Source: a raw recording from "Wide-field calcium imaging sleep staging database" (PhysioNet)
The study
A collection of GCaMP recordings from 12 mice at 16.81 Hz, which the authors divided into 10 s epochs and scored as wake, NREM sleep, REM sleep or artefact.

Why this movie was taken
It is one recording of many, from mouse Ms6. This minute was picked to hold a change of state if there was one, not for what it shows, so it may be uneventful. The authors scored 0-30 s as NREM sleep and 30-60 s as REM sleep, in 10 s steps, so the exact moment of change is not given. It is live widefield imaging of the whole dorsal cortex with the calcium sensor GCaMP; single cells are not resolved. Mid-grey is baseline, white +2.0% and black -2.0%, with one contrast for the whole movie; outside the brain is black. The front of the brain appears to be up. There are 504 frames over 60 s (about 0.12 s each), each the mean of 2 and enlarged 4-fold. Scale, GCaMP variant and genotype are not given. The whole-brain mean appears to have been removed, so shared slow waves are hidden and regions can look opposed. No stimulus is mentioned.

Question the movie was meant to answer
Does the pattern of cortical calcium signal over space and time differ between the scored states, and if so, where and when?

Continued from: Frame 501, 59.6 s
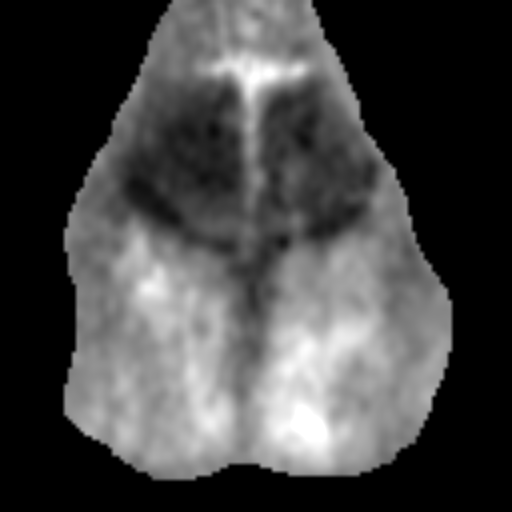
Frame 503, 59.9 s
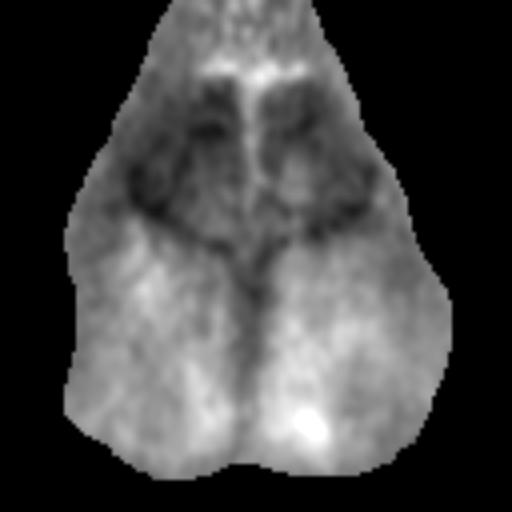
Frontal-motor cortex begins to recover from its shared dip while posterior cortex stays raised, so the REM-scored pattern is weakening at the front but still present as the movie ends. Motor areas lift on both sides by 59.8 s. By 59.9 s their inner parts are nearest the brain mean and the lateral edges lag. This would fit frontal neurons resuming firing unevenly after a brief down state, as at 35.8 s, though a shifting mean could lift them too.

The small paramedian motor focus seen at 59.4 s re-emerges in the hemisphere with the stronger posterior signal, recalling the one at 42.7 s. Motor and retrosplenial networks may be coupling there, but because the same spot also showed in scored NREM, a vessel or a less suppressed patch of cortex could explain it. The other hemisphere's somatosensory focus fades, while paired medial visual activity persists.

The suture-like line lightens at 59.8 s and darkens again by 59.9 s, too fast for slow blood-volume change alone; heartbeat pulsation or slight movement probably contributes.

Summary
The dorsal cortex of mouse Ms6 works as linked bilateral networks, probably coordinated by callosal and thalamocortical connections. GCaMP reports their summed activity relative to the brain mean. In scored NREM (0–30 s), anterior and posterior areas take turns being low: the front-to-back balance changes sign about twice a second, and posterior cortex never leads by more than 0.5% for longer than about 0.8 s. Repeated motor-somatosensory dips at 20–22 s come at roughly delta rate, and over the NREM half minute parietal dips follow paramedian motor ones by about a quarter of a second, as travelling or staggered down states would. No such lag is found in REM.

NREM-like dips continue to 32.8 s, inside scored REM. A posterior-high, frontal-low pattern then arrives in two steps, at 32.8–33.0 and 34.7–35.1 s, and posterior cortex leads the front by more than 0.5% for the remaining 27 s. The frontal dip relaxes around 39.6–42.2, 45.3 and 57–59 s, but from 35 s medial visual cortex never returns to the mean. In other mice, REM suppresses motor cortex and activates visual and retrosplenial cortex after pontine waves (PMC9653484); such input, or hippocampal drive, could sustain the pattern here but is not recorded.

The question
The movie answers this largely yes for this recording. NREM has quick, shifting, mostly modest dips (22.4 s), whereas scored REM after 33 s has a strong, lasting bias toward medial visual and retrosplenial cortex over frontal-motor cortex (35.1, 36.7–38.8, 46.5–55.8 and 59.9 s). The change comes in abrupt steps about 3 and 5 s after the scored boundary, which has only 10 s precision. The posterior-high pattern itself is not exclusive to REM, since NREM shows brief splits of the same kind (20.2, 21.0 s), as in other mice; its persistence is what differs. Two other REM recordings of Ms6 show it, one strongly only in the last 10 s of scored REM and with a weaker form in NREM, the other weakly; a NREM-to-wake recording of Ms6 does not show it, nor does one of mouse Ms10 that includes REM. Mean removal hides shared slow waves and may exaggerate opposition, and blood volume or motion may contribute.

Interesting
1. A one-sided paramedian motor focus appears with posterior activation at 42.7–45 s and at 59.4–59.9 s, but also at the same place at 8–10 s in NREM. Secondary motor and retrosplenial cortex may couple intermittently, though not only in REM. Confidence is low, because a vessel or an area spared by the frontal dip would look the same. Haemodynamic-corrected imaging across many bouts, with paired electrodes, would test it.

2. The hemispheres are unequal: retrosplenial activity is often stronger on one side, while a lateral somatosensory patch is brighter on the other (35.1 s). The same sides and the same fine patch texture recur in other sleep recordings of this mouse, so a fixed cause such as window, vessels or expression is more likely than lateralised sleep, at least for the patch. I am sure of the asymmetry and moderately confident that the patch is a fixed feature. A structural image and comparison across mice would help.

3. The front and back of the REM pattern come apart: frontal-motor cortex returns toward the mean for fractions of a second to a few seconds while medial visual cortex stays raised. These may be phasic–tonic shifts, since occipital activation is stronger in phasic REM (PMC9653484), or local frontal changes. Confidence in the separation is high, and in its meaning low. EEG theta, EMG, pontine waves and eye tracking, with the mean left in, would resolve it.

